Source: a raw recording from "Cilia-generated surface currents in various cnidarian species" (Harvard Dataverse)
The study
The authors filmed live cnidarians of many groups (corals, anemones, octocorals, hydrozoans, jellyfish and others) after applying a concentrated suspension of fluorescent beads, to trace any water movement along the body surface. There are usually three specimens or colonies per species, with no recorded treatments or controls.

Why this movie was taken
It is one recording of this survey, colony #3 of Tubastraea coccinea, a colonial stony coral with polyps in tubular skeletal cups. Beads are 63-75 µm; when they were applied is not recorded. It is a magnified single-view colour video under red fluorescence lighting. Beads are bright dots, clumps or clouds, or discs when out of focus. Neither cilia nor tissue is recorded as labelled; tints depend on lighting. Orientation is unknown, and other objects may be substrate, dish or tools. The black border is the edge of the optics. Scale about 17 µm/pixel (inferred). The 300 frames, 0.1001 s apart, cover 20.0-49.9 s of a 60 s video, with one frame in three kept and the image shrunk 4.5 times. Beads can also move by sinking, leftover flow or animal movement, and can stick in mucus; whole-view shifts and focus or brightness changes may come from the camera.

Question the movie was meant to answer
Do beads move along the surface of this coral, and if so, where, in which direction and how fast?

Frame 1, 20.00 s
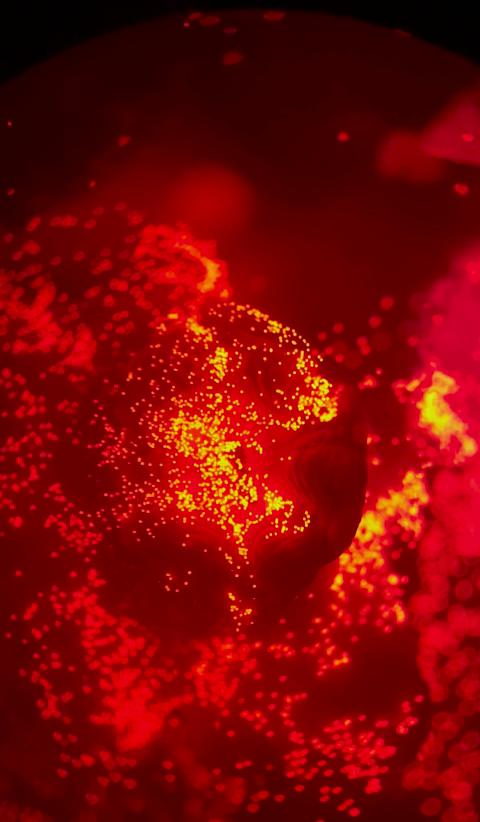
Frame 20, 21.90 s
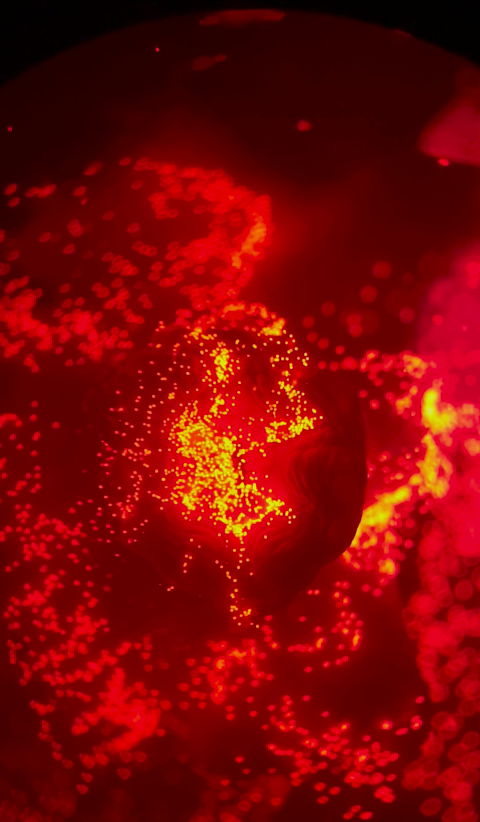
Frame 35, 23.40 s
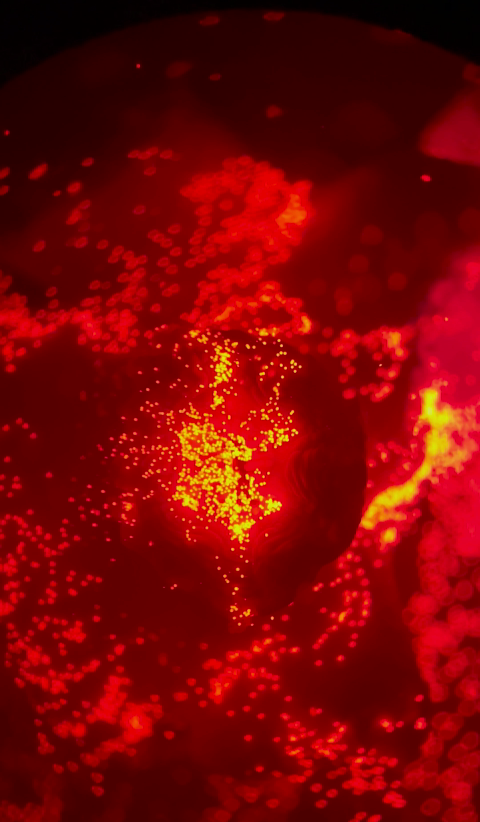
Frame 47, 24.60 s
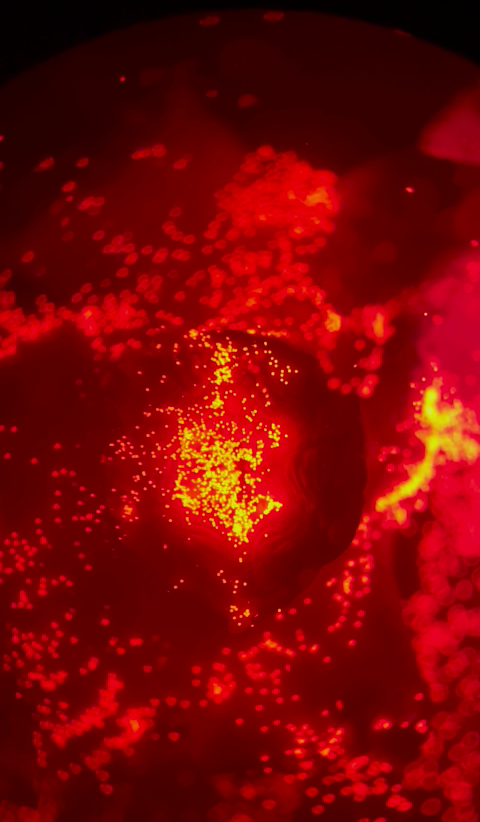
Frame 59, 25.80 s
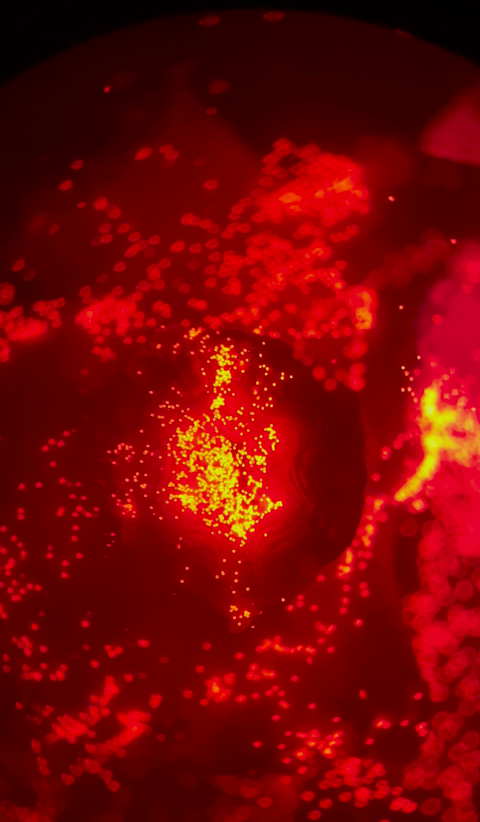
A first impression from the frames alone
The outbound lane keeps its speed while the opposing overhead drift appears to slow. The earlier notes put the defocused masses at about 2-3 mm/s near 22 s, 1.7-2 mm/s near 28-31 s and 1.1-1.5 mm/s after 40 s. The oppositely directed outbound beads stay near 0.4-0.5 mm/s throughout. An eddy driven only by the decaying drift should weaken with it. A near-surface stream of constant speed, running against faster water elsewhere, is better explained by a steady local driver such as epidermal cilia. This within-movie test of cilia against leftover flow was not drawn out in the notes. The masses may lie at different heights, so the apparent slowing could come from sampling. Cilia are not resolved.

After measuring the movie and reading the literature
Coral surface stream barely follows slowing water above
Beads in a stream beside a sun-coral polyp slowed by only about 13% while high water drifting obliquely against them slowed by about 40%, and a second film of the same polyp shows the same stream under differently directed drift, which points to a local driver, possibly cilia, that was not tested directly.

Nothing here shows cilia, their arrest, a bare skeleton or true bead height, so the cause of the stream is untested. What can be asked is whether a lane of beads running outward past one polyp of Tubastraea coccinea behaves like an eddy of the water drifting above it.

The first reader's contrast holds in part. High, defocused masses moving up and left slowed from 1.95 mm/s (seven masses, 20-28 s) to 1.11 mm/s (seventeen, 36-50 s). Confined to one region the six early and four late masses do not overlap. Disc size does not give clean depth, since masses of one size moved at two speeds together, so some of the slowing may be sampling.

The lane is steadier but not constant. In the same image cells it kept 0.99 of its speed at 32-36 s, with 0 of 31 cells falling as far as the high drift, and 0.87 at 36-50 s, with 2 of 29 falling that far and 23 of 29 slower. A regression gives a larger decline, to 0.75 over 25 s. Against the reading, a lower layer of up-left beads declines at the same rate as the lane, and individual beads pass between lane and overlying water. Coupling to that lower layer is not excluded.

The file labelled colony #2 proves to be the same polyp. It is no replicate, but it offers a natural experiment, because drift there heads left or down-left instead of up-left. For slow beads, without selecting direction, lane direction agrees within 30 degrees in 12 of 13 shared cells and speed within 25% in 11 of 13. Two other streams agree in speed in 25 of 31 and 26 of 36 cells. Limits: the lower drift is not slower in that film, only five high masses were measured there, and without the speed cut 10 of 22 lane cells reverse because drifting beads take over the median.

A local driver is therefore favoured for this one polyp. Sinking is too slow, under 0.17 mm/s as stated by the authors. Cilia are the likeliest driver by inference: the source paper reports strong surface currents in this species, and in Porites lutea ciliary vortices persist under different ambient flows and vanish when cilia are arrested. Steady convection shaped by the skeleton would also repeat in this field.

What is left as new is only the comparison of a stream with changing drift above one polyp. It has a practical side: water above was moving at 1-2 mm/s although imaging was said to begin once water had settled, so pooled track speeds may include drift (inference).

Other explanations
1. Eddy or return flow coupled to overlying water (about 15%). For: lane and lower up-left layer decline at equal rates, bead exchange between layers. Against: lane ratio 0.99 in 31 cells while high masses lost about 40%; same lane under a drift turned by about 60-80 deg. Not excluded for coupling to the lower layer, which is unsampled before 28 s.
2. Slowing is a sampling artefact of height (about 20% for much of the slowing). For: R confounded with clump size; only six early and four late region-matched masses. Against: no overlap between them.
3. Steady non-biological circulation, such as lamp heating or evaporation shaped by the skeleton (about 10%). It would also repeat in the same field; untestable here.
4. Sliding down slope (under 5%). Lane speed exceeds the stated sinking rate; mucus sheets could slide faster.
5. Bead loss or mucus ageing causing the late lane decline: possible, untested.

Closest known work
Nearest: PMC13111671 (opened): same dataset and species; reports the surface currents and attributes them to cilia. Left as new: only the comparison of a stream with changing drift above the same polyp.
PMC7200650 (opened): Porites lutea; ciliary vortices persist at ambient flows of 300 and 1300 um/s and vanish when cilia are arrested. Same principle, with the control missing here; differs in species, small vortices (200-500 um) and imposed flow.
PMC13319206 (opened at search words only): black corals, ciliary flow; no such comparison in the passage read.
Bouderlique et al. 2022, Curr Biol (cited by the source paper; not found by search, not opened): surface flow networks in reef corals.

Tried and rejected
My first colony comparison selected beads by direction, which forces a cosine near 1; it was replaced by an unfiltered one. Colony #2 as an independent replicate: rejected, same field. Depth matching by disc radius: rejected. Colony #1 as a test of decay: its R>=15 drift is nearly steady, 1.13 to 0.98 mm/s; beads against it move 0.15-0.18 mm/s, jitter not excluded. One hand-seeded follow jumped and was discarded. First script failed.
Processing: excerpting (20-50 of 60 s) hides the start and end of the decay. Keeping one frame in three and shrinking 4.5x applies equally to both flows and cannot create a difference between them. Two-dimensional projection can: heights are mixed, and upward or downward speed is lost. Cell medians mix layers unless fast beads are cut, as the 10 of 22 reversed cells show.

